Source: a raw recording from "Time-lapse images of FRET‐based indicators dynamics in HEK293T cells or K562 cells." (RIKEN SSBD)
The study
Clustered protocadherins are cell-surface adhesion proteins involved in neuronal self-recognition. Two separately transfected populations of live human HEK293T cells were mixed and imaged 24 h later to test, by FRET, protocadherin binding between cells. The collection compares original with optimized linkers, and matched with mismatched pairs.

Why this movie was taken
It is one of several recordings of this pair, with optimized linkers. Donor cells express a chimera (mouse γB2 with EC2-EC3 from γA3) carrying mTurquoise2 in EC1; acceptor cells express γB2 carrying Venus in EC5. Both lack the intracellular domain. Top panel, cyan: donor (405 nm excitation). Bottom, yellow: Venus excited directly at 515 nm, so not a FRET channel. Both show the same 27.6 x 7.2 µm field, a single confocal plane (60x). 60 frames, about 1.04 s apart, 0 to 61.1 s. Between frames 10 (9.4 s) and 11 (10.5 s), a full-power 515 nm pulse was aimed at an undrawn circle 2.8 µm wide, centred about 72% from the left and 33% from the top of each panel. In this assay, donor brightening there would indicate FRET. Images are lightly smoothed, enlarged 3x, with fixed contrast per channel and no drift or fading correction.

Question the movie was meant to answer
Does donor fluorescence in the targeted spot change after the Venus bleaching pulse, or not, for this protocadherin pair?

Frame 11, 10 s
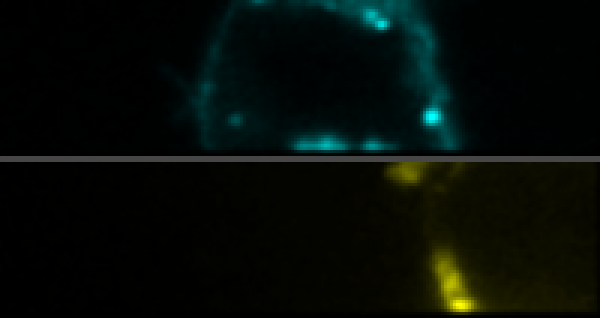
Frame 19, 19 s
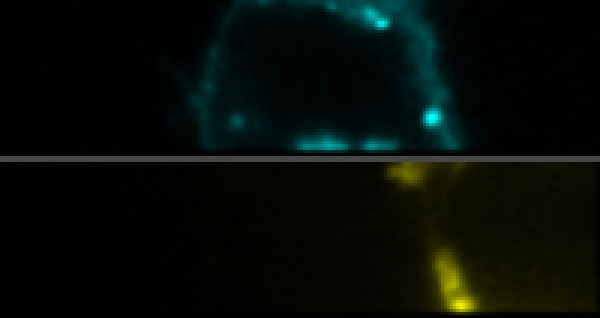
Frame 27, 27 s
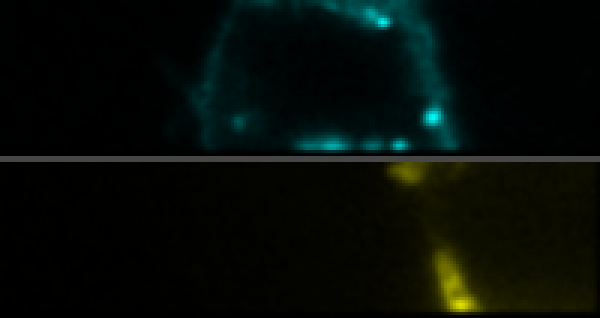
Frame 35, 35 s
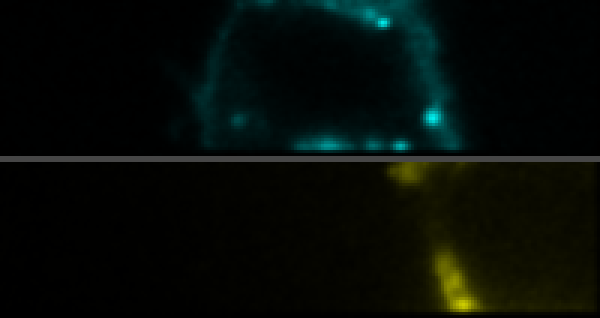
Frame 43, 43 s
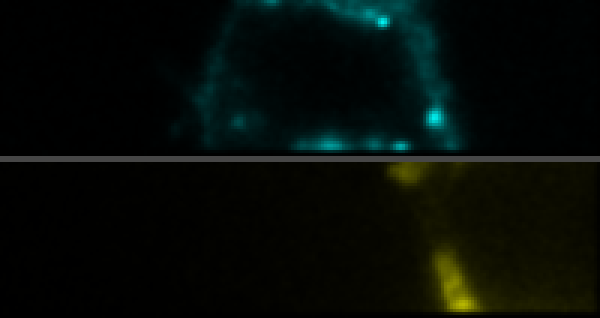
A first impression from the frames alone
Venus-γB2 without its intracellular domain hardly exchanges for 51 s although the partner is mismatched. Frames: the gap keeps only a faint trace, and the lower bright end remains abrupt and in place rather than spreading. Inference: γB2 is held by something other than its missing intracellular domain. If trans binding to the chimera is weak, trans pairing with this donor is a poor explanation for holding most of the γB2. Lateral cis assembly, crowding, restricted membrane geometry or matched contact with another γB2 membrane are alternatives. Imaging bleaching could hide a small inflow.

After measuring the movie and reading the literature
Bleached tailless protocadherin borders barely refill in 50 s
In six of six movies, a cell-adhesion protein lacking its internal tail did not measurably refill a bleached stretch of cell border in about 50 seconds, with a matching (two movies) or a non-matching (four movies) labelled neighbour; what holds it in place was not tested.

The test that would assign a cause is missing: no movie shows an unrelated membrane protein, a cis mutant or proven free membrane, and temperature is unrecorded (3). The claim kept is therefore narrow: in 6 of 6 movies, tail-less Venus-gB2 (five) or the Venus chimera (one) did not measurably refill a bleached border in about 50 s.

In the main movie corrected recovery is 0.003 despite 44% imaging fade (24). Injected into the movie's own noise, zero diffusion reads 0.000+-0.013, D=0.01 um2/s reads 0.15 and a 30% mobile pool 0.23 (40). The other five give -0.018 to 0.018 (24). D>=0.01 and a 30% pool are excluded in 5 of 6; the reverse-pair movie depends on how its bleached tip is treated (40). Not everything says zero: a forward fit prefers D=0.001 and a 3-4% mobile pool in three movies (31), and the main edge sharpens for reasons I cannot give (24).

Pairing differs while mobility does not. Apparent FRET is 23.5 and 34.9% in both matched movies, 1.2-1.3% in three mismatched ones and 4.2% in the main one (35). This supports the first reader: strong pairing with the labelled donor is not needed. A caution is that donor in the gap jumps at frame 11 in all four mismatched movies and then fades (35), so a transient, or weak pairing, is not fully excluded.

I withdraw an argument from my first version. Two rims were offered as nearly donor-free, but the stretch scored still had about 60-65% of contact donor signal, and farther out the results are mixed (40). Whether gB2 moves on free membrane is unknown.

Could the recording produce this? Smoothing, enlargement and fixed contrast cannot remove a refill of the injected size, and saturation is small in the main movie (19). One plane and a pulse that bleaches above and below it reduce the supply and could slow refill; photocrosslinking cannot be excluded.

The intracellular domain is absent by construction. Lateral assembly, crowding, unseen matched membrane and general slowness remain. LI-cadherin does refill HEK293 contacts (32), tail-less E-cadherin is more mobile than full length (28), tail-less gB4 builds arrays at matched contacts (27), and homophilic cis binding is relatively weak (36). The source paper, in the parts read, uses the pulses for FRET only; its Fig. 2d may already show the flat Venus trace for matched pairs (15, 18, 26). Nine searches found no FRAP of clustered protocadherins at mismatched contacts (7, 8, 21-23, 29, 33, 34, 39). The next experiment is FRAP of an unrelated membrane protein beside gB2 and cis mutants, at known temperature and on proven free membrane.

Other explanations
1. Preparation-wide slow membrane, low temperature, or pulse photodamage/crosslinking: about 30%. For: equal in all 6 movies; temperature unrecorded (3). Against: vesicles and filopodia change shape in several movies (9-11, 16); haze near the spot rises a few points after the pulse (30), though that may be dark-state return or out-of-focus light. 
2. Restricted reservoir, crowding or thin contact geometry: about 15%. Against: LI-cadherin refilled HEK293 contacts at D 0.124 um2/s (32). 
3. Matched trans pairing with an unseen Venus membrane: about 15%. For: the main border forks at its top. Against: would be needed in all 4 mismatched movies. 
4. Residual trans binding to the mismatched donor without good FRET geometry: about 10%. For: gap donor jumps at frame 11 in all 4 mismatched movies (0.954 to 1.106 main; 0.999 to 1.036; 0.991 to 1.079; 0.979 to 1.060), fading over the next frames (35); a pulse-induced transient is equally possible. Against: no lasting rise; the paper reports no FRET or aggregation for this mismatch (18). 
5. Inflow hidden by imaging fade: rejected for pools of 30% (40); a few percent remains open (31).

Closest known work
Nearest: PMC8593154 (opened in large part): same movies and constructs, used for FRET; mobility not discussed in the parts read. PMC11830823 (opened, selected passages): tail-less gB4 forms ordered zigzag arrays at HEK293 contacts by electron tomography; other isoform, matched, static; no FRAP in passages read. PMC3478510 (opened, selected passages): LI-cadherin refills HEK293 contacts, D 0.124 um2/s; same kind of assay, opposite result. PMC4728362 (opened, selected passages): tail-less E-cadherin recovers faster than full length, with the immobile fraction down to the level of a non-functional mutant (about 31%). PMC8901172 (opened, selected passages): precise homophilic trans, weak homophilic cis, chains end at a mismatch. PMC10544333 (opened, keyword passages): no FRAP found. PMC5106212 (search result only, not opened): gB2 structures. Left as new: a measured absence of refill for tail-less gB2 at mismatched as well as matched contacts, without a cause.

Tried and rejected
Rims as donor-free controls: withdrawn. I had cited two rims without refill (0.027, 0.015; 35), but the scored 0.9 um still carried donor at 45.6 against 70.1 and 63.8 against 106.8 on the contact (40). Beyond 0.9 um, where donor is low, results are mixed and unreliable: 0.080 and 0.050 on one rim, -0.073 and -0.513 on the other (40). With local background the first rim gave -0.070, trend -0.058+-0.013, and an edge widening from 0.73 to 1.10 um (nominal D 0.007) (24), which could be real mobility or a poor fit. The side membrane in matched 190417_09 (-0.084, donor along it) is no control either (35). Also against a flat baseline: 190417_10 trends -0.044+-0.006 per 50 s (24), probably reference or background error. Slow haze fading as proof of a mobile pool: not used (30). Mobile fraction in the reverse pair: -0.060 with only 0.97 um core, uninformative (31). Lower-border donor offset in main: a bright vesicle sets it (25). A sixth other movie: limit reached (38).

